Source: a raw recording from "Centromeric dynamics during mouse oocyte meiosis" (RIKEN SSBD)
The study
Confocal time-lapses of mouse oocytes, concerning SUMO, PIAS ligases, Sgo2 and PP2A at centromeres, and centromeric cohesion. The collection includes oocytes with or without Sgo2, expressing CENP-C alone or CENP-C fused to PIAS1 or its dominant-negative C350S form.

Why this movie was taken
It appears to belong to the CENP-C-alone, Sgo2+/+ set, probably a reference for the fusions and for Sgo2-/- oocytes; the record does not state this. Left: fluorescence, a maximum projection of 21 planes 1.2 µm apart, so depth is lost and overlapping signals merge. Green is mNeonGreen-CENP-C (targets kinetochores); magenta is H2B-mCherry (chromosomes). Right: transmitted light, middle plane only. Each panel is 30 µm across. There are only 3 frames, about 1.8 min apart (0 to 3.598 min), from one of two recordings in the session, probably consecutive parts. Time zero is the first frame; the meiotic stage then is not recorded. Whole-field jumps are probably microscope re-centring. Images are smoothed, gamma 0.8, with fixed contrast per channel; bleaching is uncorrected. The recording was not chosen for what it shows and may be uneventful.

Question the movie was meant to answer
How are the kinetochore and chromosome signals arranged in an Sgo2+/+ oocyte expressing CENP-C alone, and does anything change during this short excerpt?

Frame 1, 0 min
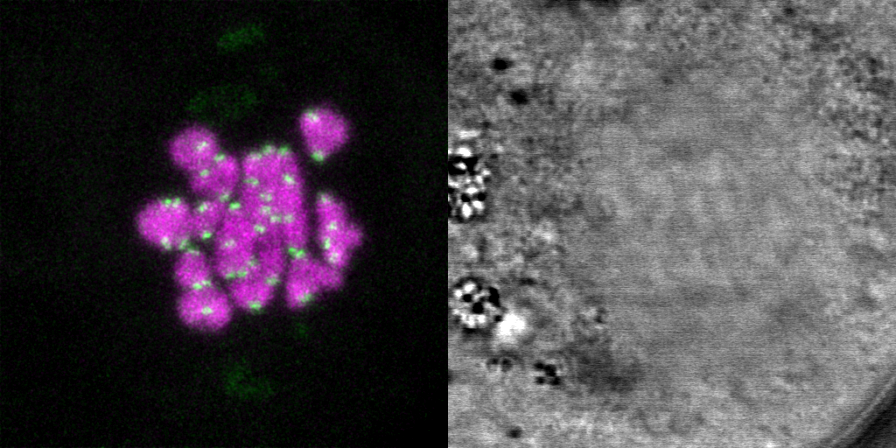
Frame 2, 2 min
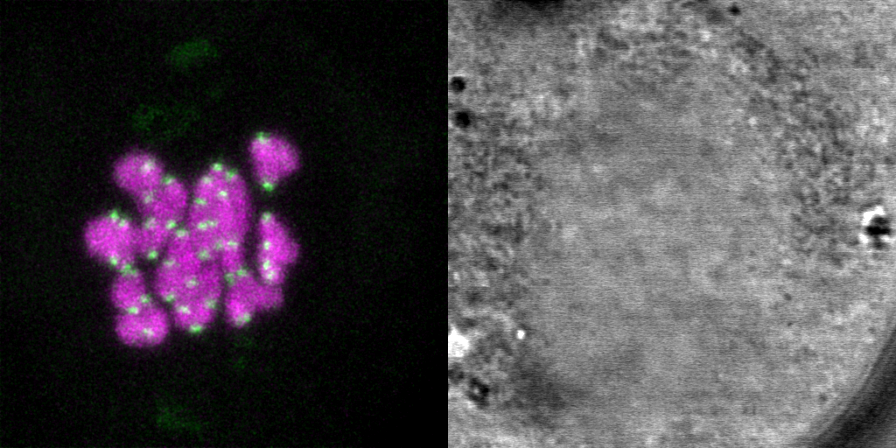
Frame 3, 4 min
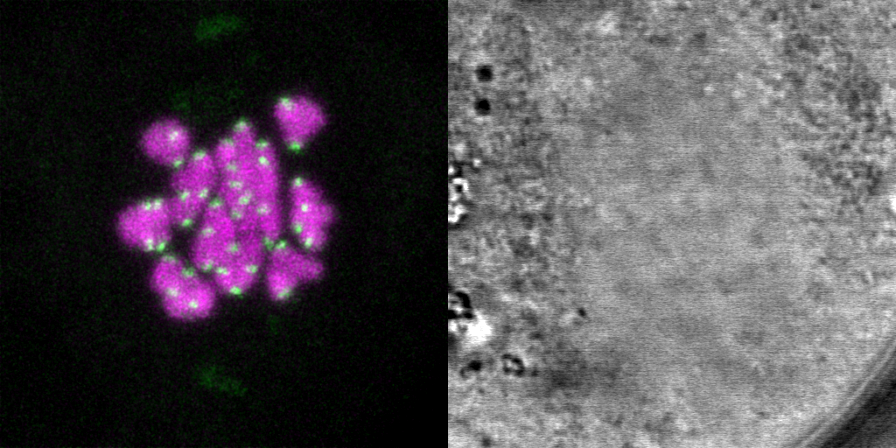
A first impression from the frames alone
Rim bivalents face inward with their kinetochores and hold their arms outward, as in a prometaphase belt. Seen: in all three frames the CENP-C foci of these bodies lie on the side facing the cluster interior, while most H2B chromatin bulges away from it. The elongated body shows this best, with four foci along its inner edge. This radial polarity appears on both flanks, so one tilted bivalent cannot explain it. Established: mouse oocyte bivalents pass through a belt-like arrangement around the early spindle before forming a plate. Inference: kinetochores engage microtubules at the spindle surface while arms are excluded from or pushed out of the microtubule mass. The width of the cluster would then partly reflect an organised belt, not only incomplete congression. The notes describe foci at opposite ends along the axis but not this inward offset.

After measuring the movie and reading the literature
Outer chromosomes face their kinetochores inward
In this mouse egg cell, four chromosome bodies at the edge of the cluster (of nine measured on the flanks) have their microtubule-attachment sites, on average, clearly nearer the middle than their bulk, and well-separated outer chromosomes do the same in all five oocytes examined.

Tests that could decide the cause were not possible: no depth, no microtubule label, no perturbation, no spindle-free control and no tracking of single bivalents. What follows is geometry in projection.

In meiosis I the kinetochores of each bivalent attach to opposite spindle poles. The first reader proposed that rim bivalents hold kinetochores inward and arms outward, as in a prometaphase belt.

For the four bodies named, this holds for the mean kinetochore position: 0.35-0.56 µm inward in 4 of 4 bodies and 3 of 3 frames, on both flanks. It does not hold for every focus or every rim body. The outlying and forked bodies have one focus on the outer side, and five other, overlapping flank bodies gave 8 of 15 inward values, with one outward throughout. The claim therefore covers four of nine flank bodies here.

Other recordings support a general tendency. Isolated rim bodies had a positive mean in 5 of 5 movies, which are four further oocytes plus the continuation of this one. In WT L8, seen end-on, 105 of 105 isolated measurements were inward (0.35 radii), while inner bodies averaged 0.03 (n=9). These are repeated views of a few bivalents. When touching bodies are included the L8 value drops to 0.22 and 16% are not inward. Inner bodies in the two Sgo2-/- movies also show a weak inward mean (0.12 and 0.14), and the latest Sgo2-/- L7 blocks fall to 0.02-0.06. A maximum projection could change offset sizes and mix neighbours, but should not make detached bodies face the centre; the isolation filter may overstate the effect.

The excerpt directly precedes the long L3 recording (correlation 0.96), which enters anaphase I about four hours later, so prometaphase or early metaphase I is likely. A belt is not shown: the side-on view hides the centre, and in L8 the disc is filled while the rim still faces inward. That persistence rests on one oocyte. Spindle-edge engagement with arms excluded is the most economical cause but remains inferred; off-centre kinetochores of telocentric bivalents probably contribute.

The belt and its filling are established (PMC5372006). The nearest paper opened, PMC12457643, already compares outer and inner bivalents for stretching and merotely in mouse oocytes. What is left is the measured inward offset, not found in the passages read; the primary belt papers and the source paper could not be read. I rate it an ordinary, partly confirmed feature of known spindle geometry.

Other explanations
1. Filled or filling plate with rim polarity rather than a belt: seen in WT L8; undecided in the main excerpt; about 65% (the complement of the belt reading).
2. Bivalent shape: telocentric chromosomes with proximal chiasmata have off-centre kinetochores (established knowledge). Explains that an offset exists, not its inward direction in isolated bodies; about 70% as a contributor.
3. Neighbours' foci assigned to the inner edge, or the filter selecting detached outlying bodies: cannot be the whole cause for bodies without contact (100% inward in WT L3, L4, L8 isolated bodies), but affects strength: L8 falls from 0.35 r to 0.22 r when contacting bodies are included. About 10% as main cause.
4. Channel misregistration: opposed flanks; under 2%.
5. Projection of tilted bivalents: a tilt can alter the size of an in-plane offset and hide depth, but would not by itself make isolated bodies all face the centre; about 5%.
6. Chromokinesin ejection versus passive exclusion of arms: untested. PMC5372006 states that congression in mammalian oocytes does not seem to depend on Kid; that is not a test of arm orientation.

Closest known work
Nearest opened: PMC12457643, mouse oocytes, Kitajima group: prometaphase belt at the rim of the equator, then plate; inner and outer bivalents (5 µm boundary) differ in stretching and merotelic attachment. Same: organism, stage, inner/outer comparison. Differs: radial kinetochore-to-chromatin offset not found in passages read.
PMC5372006 (opened), review: oocyte belt with chromosomes around the spindle, then invasion of the spindle area to form the plate; similar in human cells. No inward-kinetochore statement in passages read.
PMC5832872 (opened), HeLa: rosette and equatorial ring with kinetochores on the spindle surface, ring filled to form the plate. Mitosis; no per-chromosome offset in passages read.
PMC9101661 (opened), review: polar ejection forces on arms; not this orientation.
Not read: Kitajima 2011 and Magidson 2011 (an attempted id, PMC3219926, was not in the collection); memory that Magidson shows arms outside and kinetochores inside is only a lead.
Left as possibly new: only the numerical inward offset of outer bivalents and its presence in a filled plate in one oocyte.

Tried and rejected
Automatic components merged all but the outlier in the main movie. Hand-seeded watershed used instead; its central regions are merged and unusable as inner controls, and seeds are my choice. L8 all-body analysis: rim 0.22 r, 84% inward, n=435; inner 0.02 r but 65% inward, n=248. In its printed frames, rim bodies were not inward in 2 of 8 (frame 25, both merged regions), 0 of 9 (frame 60) and 3 of 10 (frame 100). Frame means of the rim ranged 0.04-0.42, always positive in 51 of 51 frames. Isolated-body analysis is cleaner but selects detached bodies. L7 late decline (0.02, 0.06 r) coincides with a side-on view, but that explanation was not tested. Searches exhausted.

